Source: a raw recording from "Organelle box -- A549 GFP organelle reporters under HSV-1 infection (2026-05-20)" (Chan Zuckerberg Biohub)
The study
Live human lung adenocarcinoma cells (A549), each well carrying one GFP-tagged organelle marker, are left uninfected or infected with mCherry-tagged herpes simplex virus 1 (HSV-1) at MOI 3 and filmed on a spinning-disk confocal.

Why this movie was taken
It is one of 16 fields of infected well B2, part of a systematic collection across organelle markers; nobody chose it for what it shows. Uninfected well A2 (9 fields) is the control. Four panels show one field: top left, GFP-tagged GOLGA2, a Golgi marker (maximum projection, which may not span the cells' whole depth); top right, label-free phase reconstructed from brightfield (one plane); bottom left, viral mCherry, which fills infected cells (one plane); bottom right, Hoechst, DNA (one plane). There are 8 frames, at 0, 3, 6, 9, 12, 15, 18 and 21 h after virus was added; 0.349 µm per pixel, each panel about 209 µm wide. Cells can move, divide or detach unseen between frames. Fluorescence has fixed contrast with gamma 0.7, and bright parts can saturate. Bleaching, drift and focus are uncorrected. Fields of one well may overlap and are not independent replicates.

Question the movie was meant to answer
Do the Golgi marker, cell shape, nuclei and viral mCherry signal change over 21 h after virus is added, and if so when and in which cells?

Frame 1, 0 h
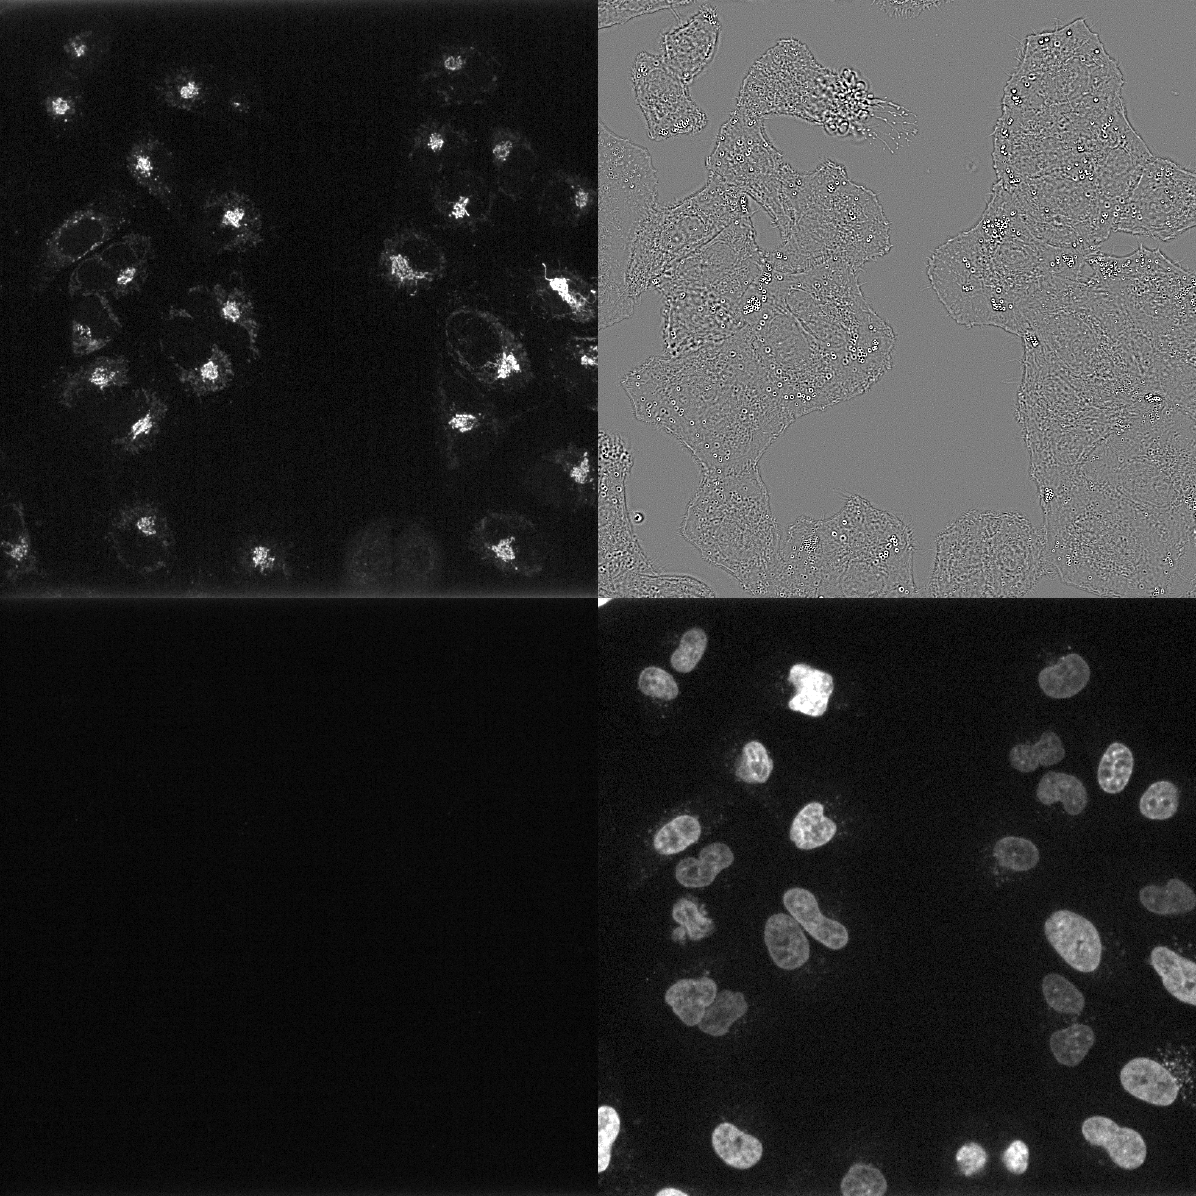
These are A549 lung epithelial cells growing as spread, flat islands with bare substrate between them. GOLGA2 (GM130) is a cis-Golgi matrix protein that helps tether vesicles and link stacks into a ribbon, which microtubules and dynein normally gather near the centrosome. HSV-1 delivers its genome to the nucleus, expresses genes in successive waves and replicates its DNA there, then uses host membranes, including Golgi-related compartments, to envelope and export virions. In other work, infection fragments the Golgi late in the cycle (PMC7948757) and rounds cells. The experiment asks whether and when that happens here, and whether it tracks viral mCherry in the same cells.

At present the cells look uninfected: mCherry is at background, as expected before viral genes are expressed, so this frame cannot show which cells have taken up virus. Most have a compact GOLGA2 cluster beside the nucleus, some with fainter signal around the nuclear rim. Nuclei are mostly smooth, with textured chromatin, but several are already lobed or indented, so shape alone will not identify infection. Near the lower edge, two small, bright nuclei sit in neighbouring cells with weak, diffuse GOLGA2 and a boundary between them. They could be daughters whose Golgi has not yet reassembled, but the uninfected well also contains interphase cells with weak, diffuse marker, so poor expression is at least as likely. One cell with a bright, irregular nucleus lies beside vesicle-like clumps and trailing fibres, perhaps stressed already.

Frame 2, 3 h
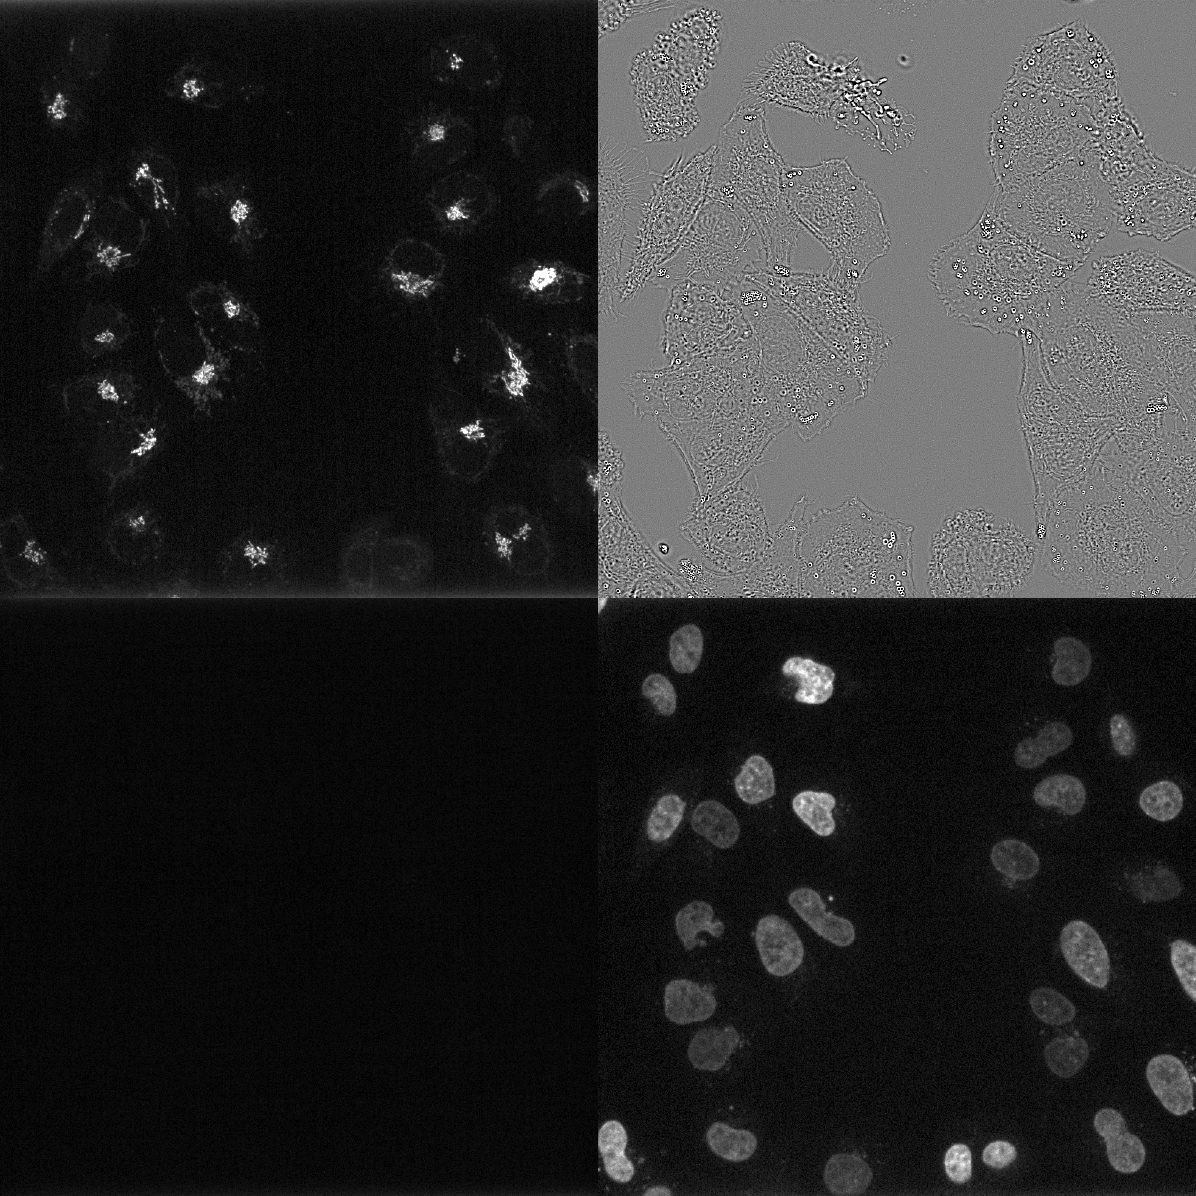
The cells remain before detectable viral mCherry, so an early infection stage is possible but unidentifiable, and changes now cannot be assigned to infected cells. Most still hold GOLGA2 in a compact juxtanuclear cluster, meaning ribbon organisation largely persists. A few clusters have stretched into strands or split in two, and two cells, in the upper-left and upper-right islands, have lost their bright cluster and show only faint signal. Golgi dispersal or movement out of the imaged depth could explain this.

The cells are also remodelling: in the left island some have narrowed, gaps have opened between neighbours, and fine fibres trail from retracting edges. Over the same 3 h, three uninfected fields spread to cover 5-6% more of the field, while this one gained none. That makes ordinary motility a weaker explanation and leaves an early response to virus or inoculum possible, though wells may differ. Several nuclei have changed outline, one bilobed nucleus becoming oval, without consistent chromatin rearrangement.

The paired lower cells still lack compact GOLGA2 after 3 h, when reassembly after mitosis would normally be complete, so they are probably two cells that express the marker weakly.

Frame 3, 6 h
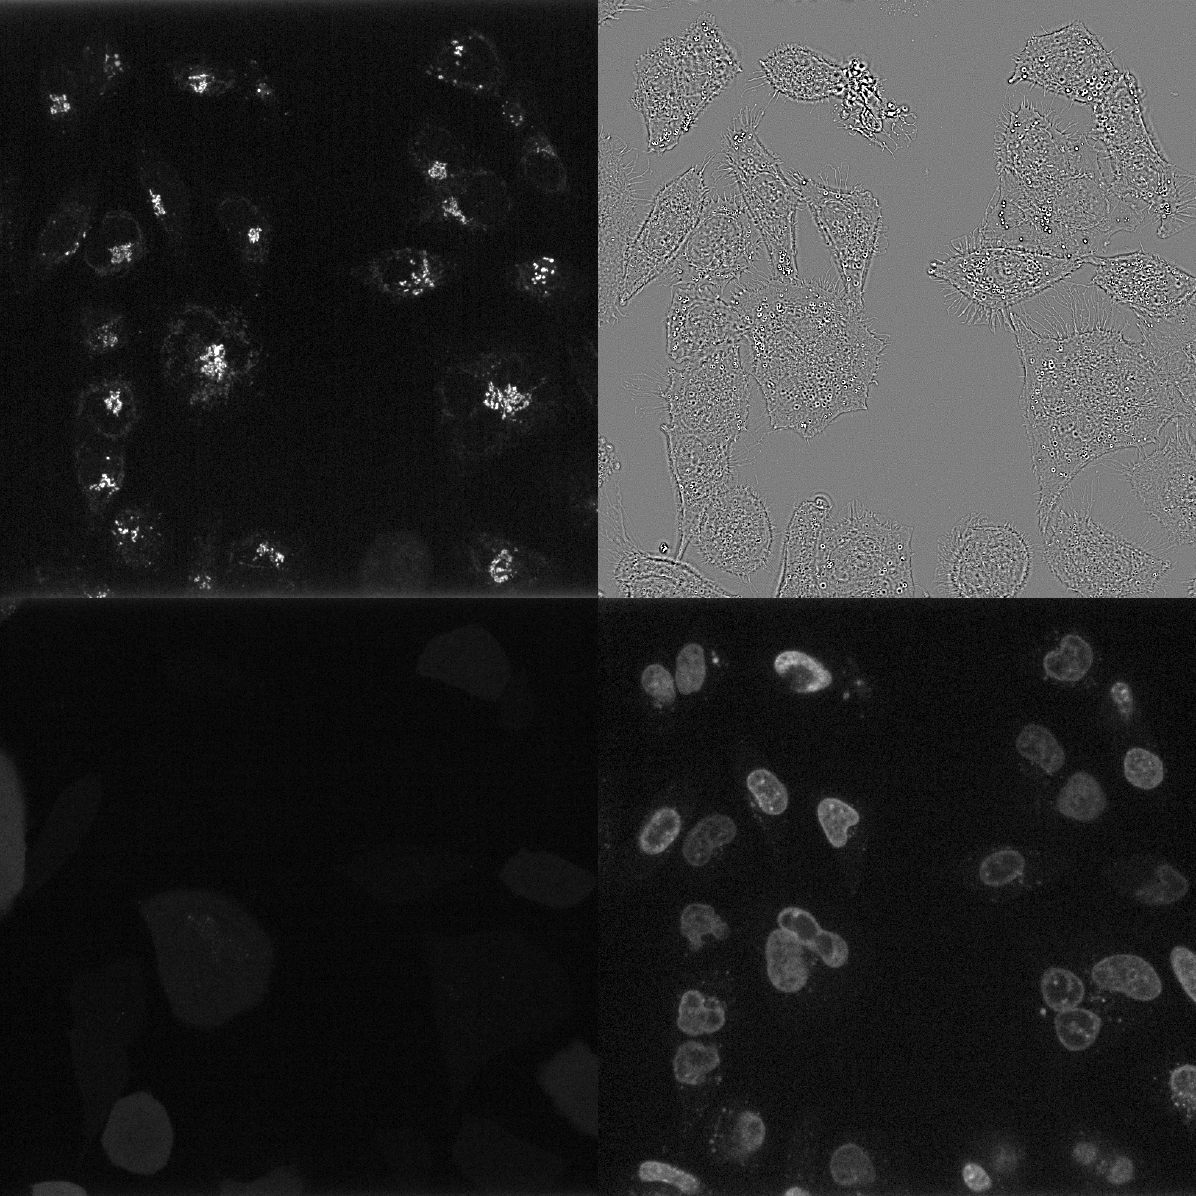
HSV-1 gene expression is now detectable: mCherry fills several cells at unequal levels, strongest at the left edge and in a rounded lower-left cell, as expected if infection is advancing asynchronously. Many nuclei now have a Hoechst-bright rim around darker interior zones, including some in cells with barely detectable mCherry. Uninfected nuclei at this time lack such rims, so this fits viral replication compartments pushing host chromatin outward, although Hoechst alone cannot identify them.

The Golgi ribbon is loosening: GOLGA2 has broken into separate puncta in the mCherry-positive upper-right cell and the spindle-shaped right-edge cell, whose cluster was compact at 3 h, but also where mCherry is faint.

In both islands, previously separate nuclei have drawn together beside a single large GOLGA2 cluster where two lay before. In the left island, mCherry fills one broad cell around them and already forms fine puncta over its nuclei. This suggests cell fusion, probably driven by viral glycoproteins, though overlapping cells remain possible; in the right cell, two of the three nuclei already flanked one cluster at 0 h, so that cell may have been binucleate before infection. Elsewhere, cells have narrowed, leaving retraction fibres.

GOLGA2 has returned in the upper-left and upper-right cells that had lost it, so the loss at 3 h was not lasting dispersal.

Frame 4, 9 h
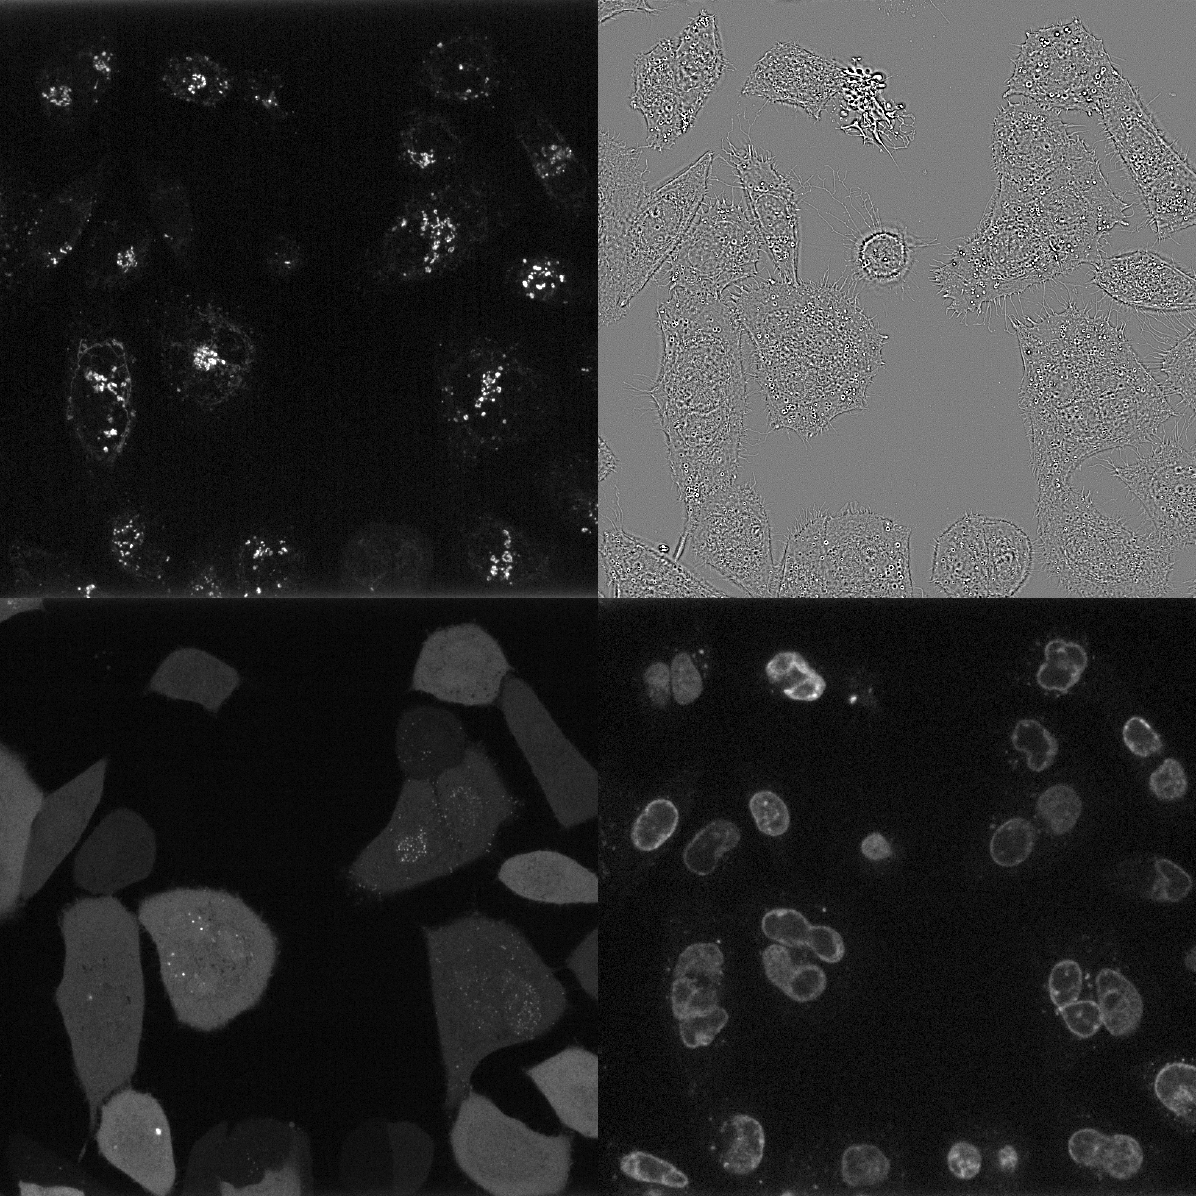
Viral gene expression has accelerated: mCherry now fills most cells, including several near background at 6 h. One is the bright-nucleus cell beside the debris, whose chromatin already surrounded dark zones; its later mCherry supports replication compartments displacing host DNA. Chromatin rims are sharper in many infected nuclei. Discrete mCherry puncta lie over nuclei in the right-hand cells, perhaps viral protein assemblies, although the tagged protein is unspecified.

Fusion probably continues. In the left column, three nuclei have gathered in one evenly mCherry-filled cell with pooled GOLGA2; in the right island, two nuclei and their Golgi have converged, but a faint boundary remains. Contact alone does not merge cells: the weakly labelled lower pair carries two different mCherry levels on either side of a straight boundary, so these are two separate cells.

GOLGA2 disperses further in the right multinucleate cell, yet stays clustered in the brighter left one, so Golgi breakup does not simply follow mCherry level. The mCherry-negative upper-left pair keeps clustered Golgi and lacks clear rims. However, two other negative cells lost most GOLGA2 signal; one also rounded with a shrunken nucleus, possibly dying, entering mitosis or infected without detectable reporter.

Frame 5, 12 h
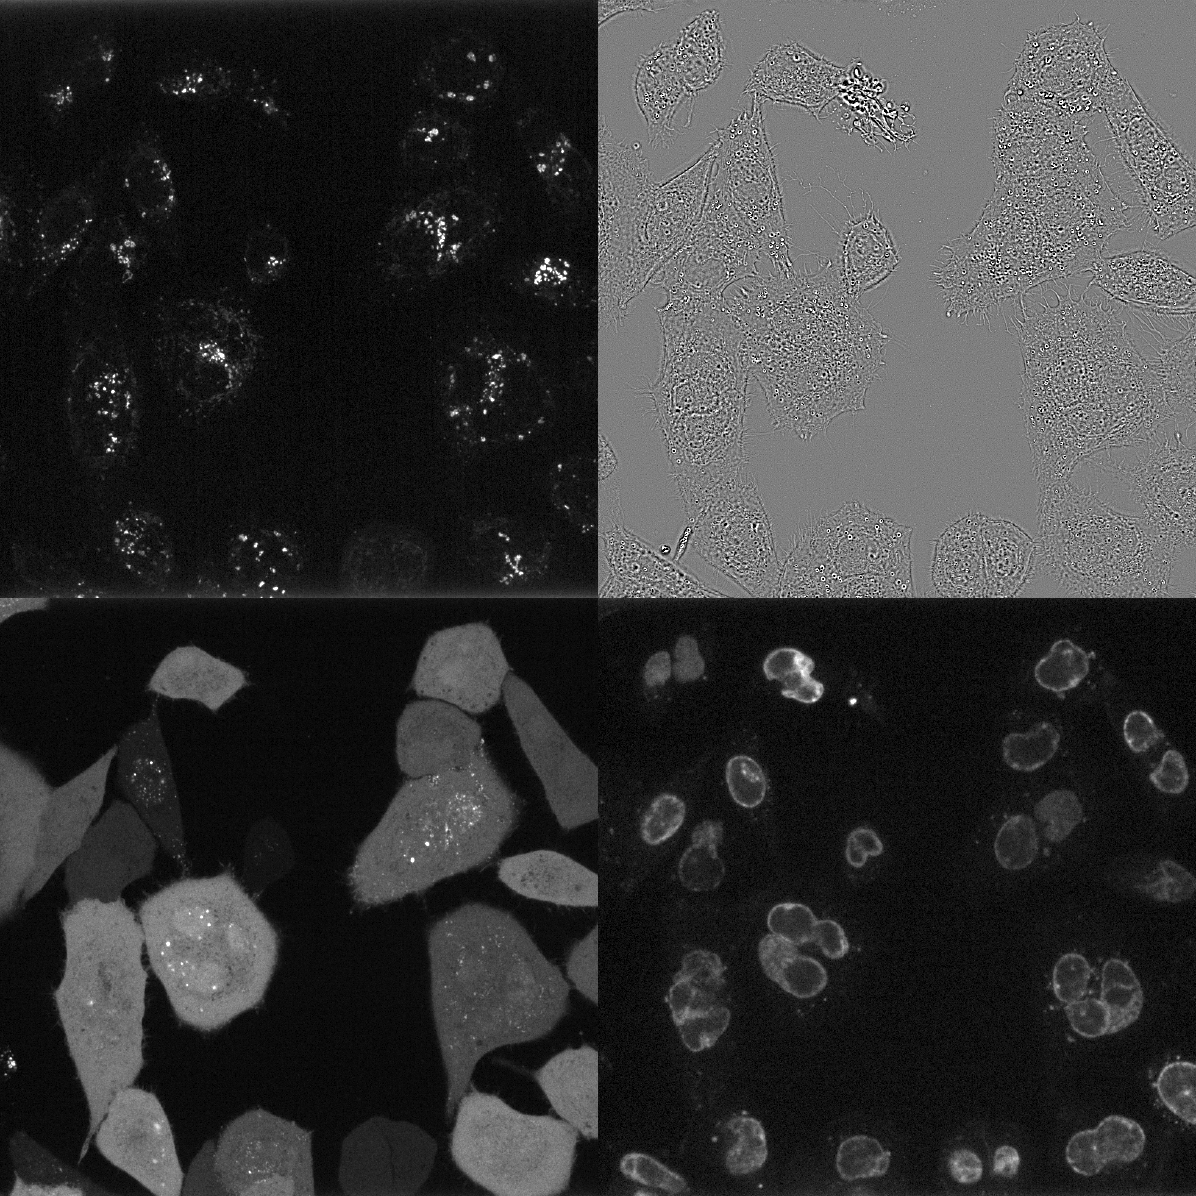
Infection is spreading through late-starting cells while viral expression rises in those already positive. The narrow upper-left cell has switched on mCherry, with puncta concentrated over its nucleus before its cytoplasm fills strongly. The right-hand cells looked like this at 9 h, so nuclear assemblies may mark an early step in reporter accumulation.

The rounded cell has re-spread. It now has faint mCherry with a few dim puncta over an indented, rimmed nucleus, and a small GOLGA2 cluster, so it was not dying at 9 h. The narrow cell's GOLGA2 is also visible again, as scattered puncta, so neither loss was lasting.

In the right island, the boundary between two cells has disappeared and mCherry is continuous around both nuclei, strengthening the case for fusion. GOLGA2 scatters further in the left-column and right multinucleate cells. In the bright spindle-shaped cell at the right edge it stays broken into large separate puncta, as at 6 and 9 h, though these now lie closer together. Most infected cells remain spread. The upper-left pair still lacks mCherry and chromatin rims, and keeps clustered though dimmer GOLGA2.

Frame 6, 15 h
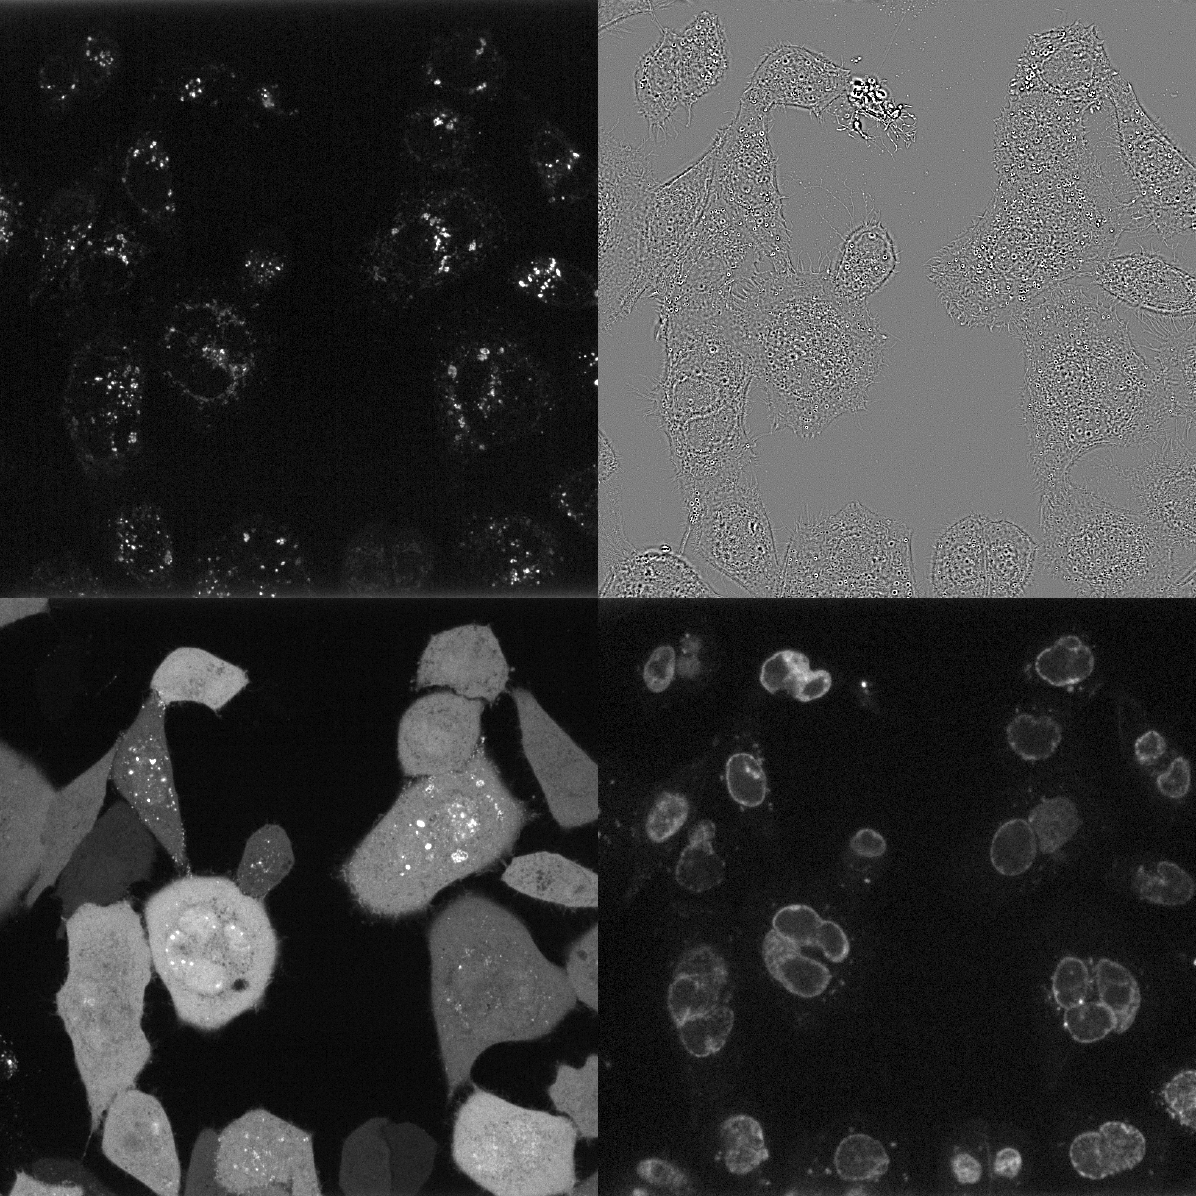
Late viral expression is still rising, and the Golgi is giving way in more cells. GOLGA2 loses its compact cluster in the brightest multinucleate cell, scattering around its grouped nuclei, and disperses in the small re-spread cell as mCherry rises there. The spindle-shaped cell, with less mCherry than the multinucleate one, had lost its ribbon by 6 h, so timing varies between cells.

In the fused right-island cell, larger mCherry bodies have joined the fine puncta, some as ring-like clusters. Viral proteins may be coalescing or collecting on membrane compartments. The narrow cell's puncta have enlarged, spread beyond the nucleus and line its margins, perhaps reflecting transport toward the surface, though virions cannot be identified.

In the small cell, the dim puncta of 12 h lay over the nucleus, but its brightest bodies now sit beside it, in the region holding the GOLGA2 puncta. mCherry may therefore gather first in the nucleus and later at juxtanuclear membranes, though in one plane the site is uncertain.

In the upper-left pair, one nucleus has gained a rim and GOLGA2 has loosened around it, with mCherry barely above background, fitting early infection. The other cell keeps a GOLGA2 cluster, while its nucleus has constricted into two unrimmed lobes. Infected cells remain mostly attached and spread.

